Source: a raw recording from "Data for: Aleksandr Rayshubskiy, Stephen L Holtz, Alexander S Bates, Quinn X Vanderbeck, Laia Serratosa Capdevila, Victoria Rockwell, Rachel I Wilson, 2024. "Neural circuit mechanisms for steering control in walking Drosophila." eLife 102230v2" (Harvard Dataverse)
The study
The authors study neural circuits for steering in walking Drosophila. This part of the deposit holds 177 two-photon trials of the central complex, from four experimental and four control flies. Pump puffs (presumably ATP) were apparently meant to activate P-EN1 neurons through the ATP-gated channel P2X2 while E-PG compass neurons were imaged.

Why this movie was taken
It is one control trial (fly 04, trial 11), inferred to carry P2X2 without a P-EN1 driver, for comparison with experimental flies. The living fly is inferred to be tethered on a ball; walking is not shown. Top: green, inferred GCaMP6f in E-PG neurons (brighter when calcium rises); magenta, red detector, source unknown. Bottom: green dF/F of the same field, black-red-yellow-white for 0 to 1.3, relative to each pixel's 20th percentile. The neuropil is not named. 250 frames, 0.242 s apart, cover 60.5 s; each averages 3 volumes of 16 planes (nominal step 5 µm), so depths overlap. Smoothed, no motion correction: brain movement can change dF/F. Scale unknown. Inferred puffs: 4.1, 10.4, 18.6, 25.1, 31.4, 37.9, 44.6, 51.2, 57.9 s.

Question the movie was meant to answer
Does the green signal change over the trial, where, and does any change bear a relation to the puff times in this control fly?

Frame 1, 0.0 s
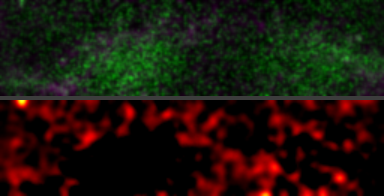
E-PG neurons are the fly's compass cells. In other work, their dendritic activity forms a single "bump" in the ring-shaped ellipsoid body that tracks heading, while their axons run to the protocerebral bridge and gall (PMC5440168). Excitatory loops with P-EN1 neurons and broad inhibition are thought to maintain the bump, and P-EN1 neurons, which combine heading with turning speed, push it round as the fly turns. Puffed ATP opens P2X2, a cation channel, and depolarises cells that express it. Without a P-EN1 driver, the puffs should not move the compass through P-EN1 neurons, leaving the fly's own turning, leaky expression, or mechanical and ATP side effects as possible causes of change.

Four seconds before the first inferred puff, GCaMP6f is dim and grainy in two broad patches of E-PG neurites separated by a weaker gap. They are probably the left and right sides of the ellipsoid body seen obliquely, with the gap near its central hole: other flies in this deposit show the whole ring in a similar view, with the same processes leaving upward and sideways. One bump should then occupy only part of the field. The left patch is nearly all at or below its 20th-percentile baseline, so calcium there is probably near its low for this trial, although brain displacement could do the same. Scattered rises in dim tissue are probably noise. No clear bump stands out yet.

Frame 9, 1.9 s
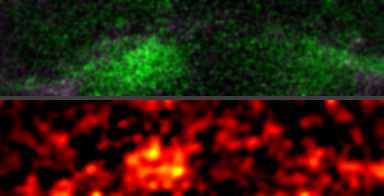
E-PG neurites in the inner part of the left patch, nearest the gap, probably fire in bursts here, before any inferred puff. GCaMP6f rises there at 1.2 s, is back near baseline by 1.7 s, and returns to the same place at 1.9 s, up by roughly half to one baseline unit. Puffed ATP therefore cannot be the cause; the fly's own compass activity is a plausible one.

The outer left patch stays low, so this is local excitation rather than brightening of all E-PG neurites, as expected if the bump occupies one part of the ellipsoid body ring. A strand leaving the far side of the right patch also rises at 1.9 s; it may be an axon tract carrying output from the same neurons.

The flicker between adjacent frames is fast even for GCaMP6f. Red-channel landmarks hardly shift sideways but drop slightly at 1.7 and 1.9 s, so brain movement may contribute. Similarly, the left patch's rapid recovery by 0.2 s makes displacement more likely at 0.0 s.

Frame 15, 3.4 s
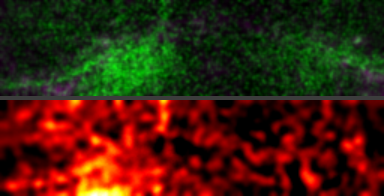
E-PG neurites in the inner left patch go from weak activity to a strong calcium transient, still before the first inferred puff. GCaMP6f climbs sharply by 2.2 s, exceeds the 1.3 display limit from about 2.4 to 2.9 s, then drops by 3.2 s. By 3.4 s the strongest rise lies farther out in the same patch, so activity has probably passed to neighbouring neurites, as when a compass bump moves round the ellipsoid body. The fly's own turning could drive this, but walking is not shown.

A thin process joining the patch brightens with it and fades slightly later, probably an axon or primary neurite of the same neurons. Red-channel landmarks drop slightly, most at 2.4 s, so the brain did move, but the rise is just as strong once that shift is allowed for, and it fills the whole inner patch. This favours real calcium entry.

A fine strand leaving the right side is raised from 1.9 to about 2.9 s, then weakens, while its red signal stays steady. It is probably an axon tract of the same E-PG neurons, possibly bound for the gall.

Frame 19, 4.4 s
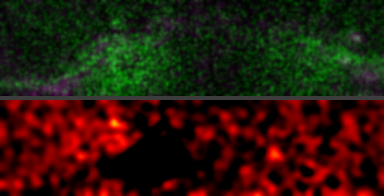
E-PG activity moves outward through the left patch and then fades, starting before the inferred 4.1 s puff. The inner neurites fall to or below baseline by 3.6 s, and this quiet zone spreads outward through 4.4 s. GCaMP6f stays high farther out until 3.9 s, with the outlying strand raised from 3.6 to 4.1 s, then falling. The process that was bright at 3.4 s dims, while a separate spot farther out persists from 3.9 s, as expected if neighbouring neurons took over.

This strengthens the idea of a compass bump travelling round the ring, with inhibition probably silencing the cells it leaves. The outer neurites reach the lower edge of the field, so the bump may also be passing out of view. Red landmarks barely shift, which makes sideways displacement an unlikely cause, though drift in depth could deepen the broad dark zone.

No rise follows the puff by 4.4 s, though one later frame is too little to exclude a delayed effect. The right patch shows only flicker.

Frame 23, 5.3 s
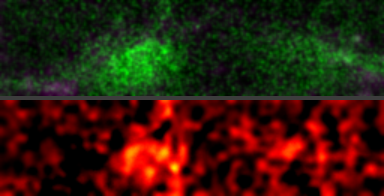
E-PG activity returns to the inner left patch, reversing the outward shift seen earlier. The silent zone refills within one frame, by 4.6 s; GCaMP6f then builds through 4.9 s into a compact cluster at 5.1 s that is still raised at 5.3 s, weaker than the pre-puff transient. Meanwhile the outer neurites fall toward baseline, and the isolated spot beyond them peaks around 4.6 to 4.9 s, then fades as a process farther inward brightens at 5.1 s. This exchange resembles a compass bump swinging back, with inhibition probably quieting the cells it leaves.

The rise starts about 0.5 s after the inferred 4.1 s puff, so a delayed puff effect is possible. However, the same neurites fired more strongly before any puff, so the fly's own turning remains plausible. The very fast refilling may include some brain movement in depth, but that alone would not readily explain the opposite changes. The right patch rises only modestly at 5.3 s, within its usual noise, so the bump appears to stay on the left side of the ring.

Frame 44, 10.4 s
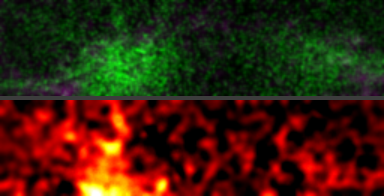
E-PG activity in the left patch goes through another cycle: firing, near silence, then a stronger burst that shifts outward. The inner neurites stay active through 6.3 s, but GCaMP6f there drops close to baseline by 7.0 s and remains low at 7.8 s. They recover by 8.7 s, and by 9.7 s strong calcium reaches from the inner edge well into the outer patch. At 10.4 s the inner neurites are mostly quiet while the outer ones stay high.

The attached processes follow this handover: the inner one is bright at 9.7 s, and one farther out takes over by 10.2 s. That favours successive recruitment of neighbouring neurons, probably a compass bump driven round the ring by the fly's turning. The outer right strand fades with the inner neurites, as it would if it carried the same neurons' axons. Red landmarks drop slightly at 10.4 s, so movement may add to the lower-margin rise.

The burst was under way before the inferred 10.4 s puff, which cannot have started it, and lags the 4.1 s puff by over four seconds. The right patch stays quiet, as a single bump on the left side would leave it.

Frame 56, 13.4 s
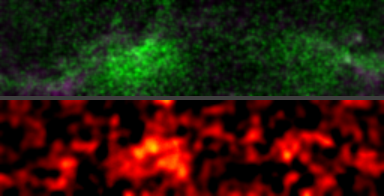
E-PG activity in the outer left patch decays after its burst, the whole patch falls nearly silent, and firing then restarts in the inner neurites. GCaMP6f in the outer neurites drops partly from 10.4 to 10.9 s, lingers near half a baseline unit through 12.4 s, then falls abruptly to baseline by 12.6 to 12.9 s. The outer process stays raised through 12.2 s, so a few neurons probably keep firing until then. By 13.4 s the inner neurites are moderately active again and the inner process brightens with them, repeating the earlier pairing.

During the lull the bump may have weakened, since in other work its amplitude varies with turning speed (PMC5440168), or moved to a part of the ring outside this cropped field. The right patch does not take over.

The inferred 10.4 s puff is followed by decline, not excitation. It could have contributed, but the decay had begun before it in the inner neurites, and the restart comes about 3 s late. Landmarks barely move during the abrupt fall, so sideways displacement does not explain it.

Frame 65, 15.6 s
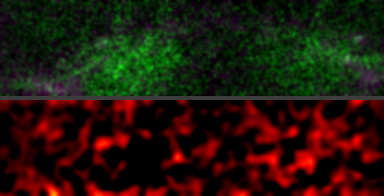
E-PG neurites in the inner left patch complete a brief burst and then fall quiet, with at most a weak handover to their outer neighbours. GCaMP6f jumps from moderate at 13.4 s to near the display limit across this compact region at 13.6 s and peaks at 13.9 s. By 14.1 s it has partly decayed, while the attached inner process is still raised, again lagging the patch. By 14.6 s the inner neurites are near baseline, a fall fast enough to suggest that firing stopped abruptly, perhaps through inhibition. The lower outer neurites and their process rise weakly from 14.6 to 15.1 s, then the patch is largely at or below baseline through 15.6 s.

The bump may have collapsed, or passed quickly beyond the edge of the field. Landmarks sit slightly higher during this burst but lower during the first transient, so one direction of brain movement cannot produce both. The right patch shows only noise-level rises.

The burst peaks about 3.5 s after the inferred 10.4 s puff and ends well before the next, so tight coupling to puffs looks unlikely; intrinsic compass activity fits better.

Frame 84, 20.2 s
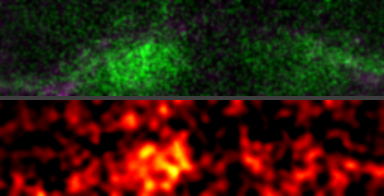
E-PG neurites in the inner left patch recover from near silence and build, unevenly, toward a stronger burst. GCaMP6f rises there from 16.3 s to a short peak at 16.8 s, then activity appears briefly in the lower outer neurites at 17.3 s before the whole patch falls quiet at 17.7 s. This may be a small, weak version of the outward handover. The inner neurites rise again to 18.7 s, fall by 19.0 s, and are strongest at 20.2 s, though still below the earlier saturated peak. The outer neurites stay weak during this second build-up, so it looks like renewed firing of one local group, probably the compass bump returning to a place it has used repeatedly.

The 18.7 s rise nearly coincides with the inferred 18.6 s puff, but it is already beginning at 18.5 s and collapses within a frame, and similar bursts arose without a puff, so coincidence is plausible. At 16.8 and 18.7 s the rise is strongest along the patch's upper edge, but red landmarks stay put, which favours local calcium over displacement. By 20.2 s the patch's core is also brighter. The right patch stays quiet.

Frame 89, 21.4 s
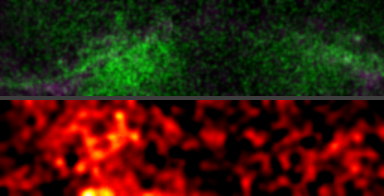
E-PG activity holds in the inner left patch and then passes outward again, as a compass bump leaving this position would. GCaMP6f stays high across the inner neurites from 20.4 to 20.9 s. At 20.9 s a strong rise appears in neurites at the lower outer margin, while the inner group is still active, so the two overlap before the inner calcium decays. By 21.4 s the inner neurites are near baseline, and the remaining rise is farther out.

The processes repeat the earlier pairing: the inner one peaks at 20.9 s and fades by 21.4 s, when the next one outward brightens. This recurring sequence favours recruitment of neighbouring neurons round the ring, probably with inhibition silencing the first group. Red landmarks sit slightly low at 20.2 to 20.4 s but are back in place by 21.1 s, while the outer rise persists, so displacement does not explain the handover.

The handover comes over 2 s after the inferred 18.6 s puff and resembles the one already under way before the first puff, so spontaneous turning remains plausible. The right patch shows only weak, scattered rises, as expected with a single bump on the left.

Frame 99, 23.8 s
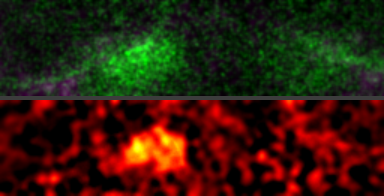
E-PG activity in the outer left patch dies away, the patch goes quiet, and a compact group of inner neurites then fires again. GCaMP6f farther out falls quickly by 21.6 to 21.9 s and is mostly weak by 22.1 s, although the lower outer neurites flicker at the field edge through 23.1 s, probably a few cells still firing weakly. The inner neurites sit at or below baseline from 22.6 to 23.1 s, stir faintly at their inner edge at 23.3 s, and by 23.8 s are up by most of a baseline unit. This rise has sharp borders, is strongest in the upper part of the inner patch, and occurs while red landmarks barely shift, which favours real calcium entry, probably the compass bump reforming at a familiar position. The attached inner process is only starting to brighten; earlier it often lagged.

The burst comes about 5 s after the inferred 18.6 s puff and over 1 s before the next, so intrinsic activity, perhaps linked to turning, fits better than a puff response. The right patch shows no matching rise.

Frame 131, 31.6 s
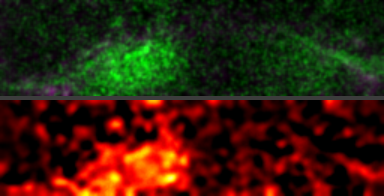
E-PG activity in the left patch dies out, returns as one of the trial's strongest bursts, passes outward and comes back to the inner neurites, as a compass bump moving out and back would. The inner burst repeats at 24.3 s and is near baseline at 25.0 s, before the inferred 25.1 s puff. After another second of near quiet, outer neurites stir from 26.0 s, both groups are raised at 26.5 s, and GCaMP6f then jumps at 26.7 s, touching the display limit across part of the inner core while the outer patch is also high. The inner calcium is nearly gone by 27.5 s; the outer group stays raised, and the process above it brightens at 27.7 s. At 28.4 to 28.9 s the inner neurites are silent, probably through local inhibition, while the outer ones remain moderately active. The inner group refills by 29.4 s, and both are strong by 31.1 s.

The burst begins about 1 s after the 25.1 s puff and peaks 1.6 s after it, so a puff effect is possible, although a stronger burst preceded all puffs. The second recovery was under way before the 31.4 s puff.

Red landmarks sit lower at 26.5 and 31.6 s, so movement probably exaggerates the lower-margin rises, but the 26.7 s core survives allowing for that shift. The right patch stays quiet.

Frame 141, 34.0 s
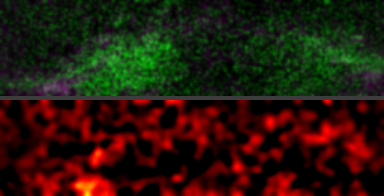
E-PG activity in the left patch contracts onto its inner neurites and then dies out, ending the burst that began before the inferred 31.4 s puff. GCaMP6f at the outer margin falls first, by 32.1 s. By 32.8 s a compact inner group remains moderately raised beside outer neurites near or below baseline, and the inner process above it is still raised. This group weakens at 33.3 s and is near baseline by 33.5 s. The inward narrowing fits a compass bump settling on fewer neurons, probably with inhibition quieting the others, before it weakens or leaves.

At 33.8 s inner and outer neurites rise weakly together, and at 34.0 s the inner ones are quiet while a spot at the lower outer margin remains. This could be a small outward handover. The rise spans only two frames at the field edge, and red landmarks sit slightly higher, so movement may contribute.

The puff is thus followed mainly by decline, giving no sign of excitation. The right patch does not brighten as the left falls, so the bump has not visibly moved across the ring.

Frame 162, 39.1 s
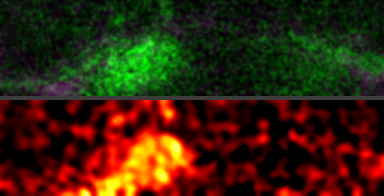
E-PG neurites in the left patch fall silent, fire a compact inner burst, fall silent again and then fire more broadly. The lower outer spot is gone by 34.3 s, but the outer process is bright at 35.0 s, while the patch is nearly silent. This could be the usual lag, so the spot at 34.0 s was probably at least partly real outer activity.

The outer neurites rise weakly at 35.5 s, then the inner ones fire from 36.0 to 36.7 s. GCaMP6f comes near the display limit only in the upper inner neurites at 36.4 s, about 5 s after the last inferred puff, then fades. Red landmarks shift upward at 36.7 to 36.9 s, so movement exaggerates the upper rim then, but the burst was established before that shift. By 38.2 to 38.6 s most of the patch is at or below baseline. Calcium then returns in the outer neurites and their process at 38.9 s, and at 39.1 s spans inner neurites to the lower outer margin, with both processes raised, consistent with a compass bump re-entering across a wider group.

The silence begins within about 0.3 s of the inferred 37.9 s puff and the recovery about 1 s after it, so a puff effect is possible, but the 36.4 s burst again shows none is required. The right patch stays quiet throughout.

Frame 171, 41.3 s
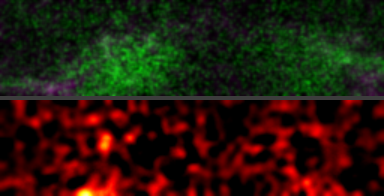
E-PG activity concentrates in the inner left patch, builds into one of the trial's longest strong bursts, then collapses. GCaMP6f rises in a compact inner core that touches the display limit by 39.6 s and stays near it through 40.3 s, while the lower outer margin fluctuates at moderate to strong levels. The inner process brightens as a continuation of this core, as expected if the same neurons carry the calcium. The outer right strand is also raised around 40.1 to 40.6 s, in step with the core, probably as an axon tract of these neurons. A compass bump settling mainly on one group, perhaps through recurrent excitation and inhibition of neighbours, would fit.

Calcium in the inner core is still fairly high at 40.8 s but near or below baseline by 41.3 s, leaving a lower outer spot that may begin another handover. Landmarks are close to their usual place during the fall, so sideways displacement does not explain it.

The inner burst is strong by about 1.2 s after the inferred 37.9 s puff and peaks about 2.3 s after it; a delayed contribution remains possible, but the comparable pre-puff burst shows none is needed. The right patch stays quiet.

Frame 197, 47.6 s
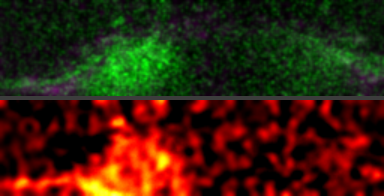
E-PG neurites in the left patch fall silent, fire a brisk inner burst that passes outward, and later fire together over a wide area. By 42.3 s GCaMP6f is below baseline across almost the whole patch, so the lower outer spot at 41.3 s led to no sustained handover. The inner group starts to rise at 44.5 s and jumps at 44.7 s, coinciding with the inferred 44.6 s puff, with outer neurites joining. The inner calcium is gone by 45.4 s, while the outer neurites and the process above them carry on, the process brightest at 45.4 to 45.7 s. This again resembles a compass bump leaving, with inhibition probably silencing the cells behind it.

The outer neurites then stay active for most of 45.9 to 47.4 s, and by 47.6 s the inner ones join them. The outlying strand brightens with them at 47.1 to 47.6 s while its red signal stays steady, so it is probably a process of the same neurons. Landmarks sit lowest at 47.4 s, so movement may exaggerate the lower edge.

The 44.7 s burst begins just before the puff, so the puff need not have caused it. The later broad rise comes 2 to 3 s afterwards; a delayed effect is possible, but similar broad firing preceded the 10.4 s puff. The right patch stays quiet.

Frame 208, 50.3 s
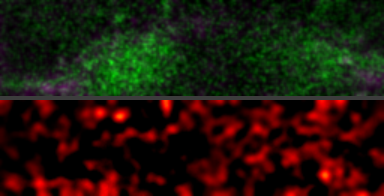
E-PG neurites in the left patch drop out of their broad firing, regroup into a moderate inner burst, then fall silent, which suggests a compass bump weakening, reforming and leaving again. GCaMP6f falls steeply by 48.1 s while the outer process above the patch peaks, repeating the usual lag. Activity stays weak and patchy through 49.1 s. The inner core is moderately raised from 49.3 to 49.8 s, below the 40.3 s peak; a little activity shows at the lower outer margin at 50.1 s, and by 50.3 s nearly the whole patch is at or below baseline, with short stretches of both processes still raised. Those lit processes favour a real end to firing, probably helped by inhibition.

The strong lower edge and outlying strand vanish together after 47.6 s. Red landmarks return to place at about the same time, so movement may have helped, but the strand's steady red signal suggests the outer neurons and their process really fell quiet together.

The inner burst builds about 5 s after the inferred 44.6 s puff and ends before the next at 51.2 s, so intrinsic activity fits better. The right patch offers only noise-level flicker.

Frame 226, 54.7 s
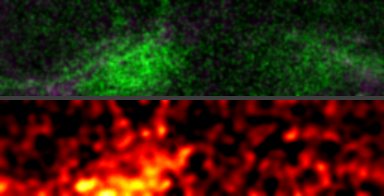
E-PG neurites in the left patch fire briefly together, fall silent for nearly three seconds, then return in a stronger, broader burst. GCaMP6f rises moderately across inner and outer neurites at 50.8 to 51.0 s, just before the inferred 51.2 s puff, and is gone by 51.5 s, so the puff is followed by loss of activity rather than excitation. The patch stays mostly at or below baseline through 53.9 s, with only short-lived, weak rises. The right patch does not brighten in exchange, so the bump has weakened, been suppressed by inhibition, or moved to a part of the ring outside the field.

At 54.7 s the lower outer neurites lead the return, with calcium reaching the patch's core and both attached processes raised, which supports renewed firing of several neighbouring groups, probably the bump coming back. The outlying strand brightens with the outer neurites, as a process of the same cells would. Landmarks sit slightly low, so movement may exaggerate the lower margin.

This recovery comes about 3.5 s after the puff, too late and too similar to unprompted bursts to suggest tight coupling.

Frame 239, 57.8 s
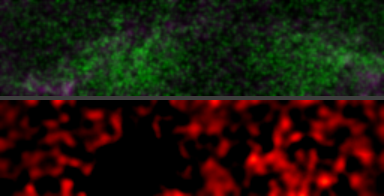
E-PG neurites in the left patch concentrate their broad activity into the trial's second-strongest inner burst, pass it outward, then fall silent just before the inferred 57.9 s puff. GCaMP6f passes the display limit at the inner edge by 55.2 s and across much of the inner core at 55.4 to 55.6 s, and the inner process brightens as its continuation. This favours strong firing of one neighbouring group, and supports the 54.7 s recovery being largely real. By 56.1 s the outer neurites are as bright as the fading core; at 56.4 s a spot on the outer process is bright, and at 56.6 to 57.1 s the inner neurites are quiet while the lower outer margin and its outlying strand stay raised. The compass bump probably moved outward again.

By 57.6 to 57.8 s nearly the whole patch is at or below baseline. The outlying strand dims with it while its red signal stays steady, which points to the neurons falling quiet, perhaps through inhibition or because the bump left the field. Landmarks barely move. The right patch stays quiet.

The peak comes over 4 s after the 51.2 s puff, again arguing against tight coupling.

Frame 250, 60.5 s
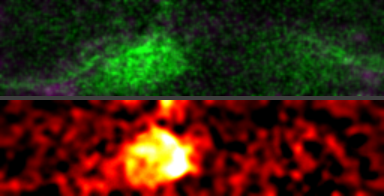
E-PG neurites in the inner left patch end the trial with one of its strongest bursts, after about two seconds of mostly weak activity. GCaMP6f recovers only patchily from 58.3 s, with a small rise at 59.0 s, and the core is dark again at 59.5 s. The lower outer neurites are raised by 60.0 s, ahead of the inner ones. Within the next half second calcium concentrates in the inner group, passing the display limit at its innermost edge while the outer margin weakens. The inner process is bright too, suggesting that one neighbouring group fires strongly while inhibition probably quiets the rest, as when a compass bump moves inward and sharpens. Red landmarks barely shift between 60.0 and 60.5 s, so displacement alone is unlikely to explain the core.

The burst peaks about 2.6 s after the inferred 57.9 s puff, like the one at 40.3 s. However, the patch was mostly quiet 2.6 s after the 31.4 s puff, and the burst at 2.4 to 2.9 s preceded all puffs. Intrinsic activity, perhaps driven by turning, therefore explains this trial best, though a weak delayed effect cannot be excluded. The right patch never brightened, so whenever the bump was visible it lay on the left side of the ring.

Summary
E-PG neurons hold the fly's heading as a local bump of activity. In other work, excitatory loops and inhibition maintain the bump, and P-EN1 input moves it as the fly turns. The two patches here are probably the left and right sides of the ellipsoid body, because other flies in the deposit show the whole ring in a similar view. Only the left side switched repeatedly between near silence and local firing. Its inner neurites gave the trial's strongest transient at 2.4 to 2.9 s, before any inferred puff. Activity then passed outward by 3.9 s and returned inward by 5.1 s. Similar outward handovers followed at 9.7 to 10.4, 20.9 to 21.4, 26.7 to 27.7, 44.7 to 45.7 and 55.4 to 57.1 s. Inner bursts recurred, including at 13.9, 23.8, 26.7, 36.4, 40.1, 44.7, 55.4 and 60.5 s, separated by lulls such as 12.9, 38.4, 42.3, 52 to 54 and 57.8 s. Attached processes brightened with their neighbouring neurites or slightly later. A bump entering and leaving this part of the ring is the likeliest explanation, probably driven by the fly's own turning, though walking is not shown. Brain movement probably exaggerated some edge changes, but the strong bursts survive allowing for measured shifts.

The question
Partly answered. GCaMP6f clearly changes, almost entirely in the left patch, alternating between inner and outer neurites (10.4, 23.8 and 60.5 s). Right-patch changes stay within noise. No consistent relation to the puffs is visible: a strong burst precedes all puffs (2.4 to 2.9 s), the 10.4 s puff falls within a burst already under way, the 44.7 s burst begins just before its puff, and the 31.4 and 51.2 s puffs are followed by decline. On average the inner neurites are no brighter in the 3 s after a puff than in the 2 s before. By contrast, in one experimental trial (fly 17, trial 14) the signal on one side of the ring rose by about 1.2 baseline units after puffs. Bursts at 26.7, 40.1 and 60.5 s follow puffs by 1.6 to 2.6 s, so a weak or occasional effect remains possible; even a moderate response after every puff could be missed amid this ongoing activity. Puff times are inferred, and this is one control trial.

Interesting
First, strong activity stays one-sided. A single bump on the left of the ring explains this if the neuropil is the ellipsoid body, which is likely but not certain. The right patch does not brighten even when the left is silent, so weak labelling or poor depth coverage there remains possible. An anatomically registered stack of the whole ring would settle it.

Second, inner neurites fire repeatedly at the same place, while the outer ones often take over afterwards. The fly may be swinging around a favoured heading, with bump movement recruiting neighbouring cells. I am fairly confident of the handovers but not of the heading link. Ball tracking alongside bump position would test it.

Third, nearly the whole patch sometimes falls silent (38.4, 42.3, 52 to 54 s). The bump may weaken, leave the cropped field through its lower edge, or be lost through depth drift. Confidence is low. Motion-corrected imaging of the complete ellipsoid body, with walking speed, could separate these.

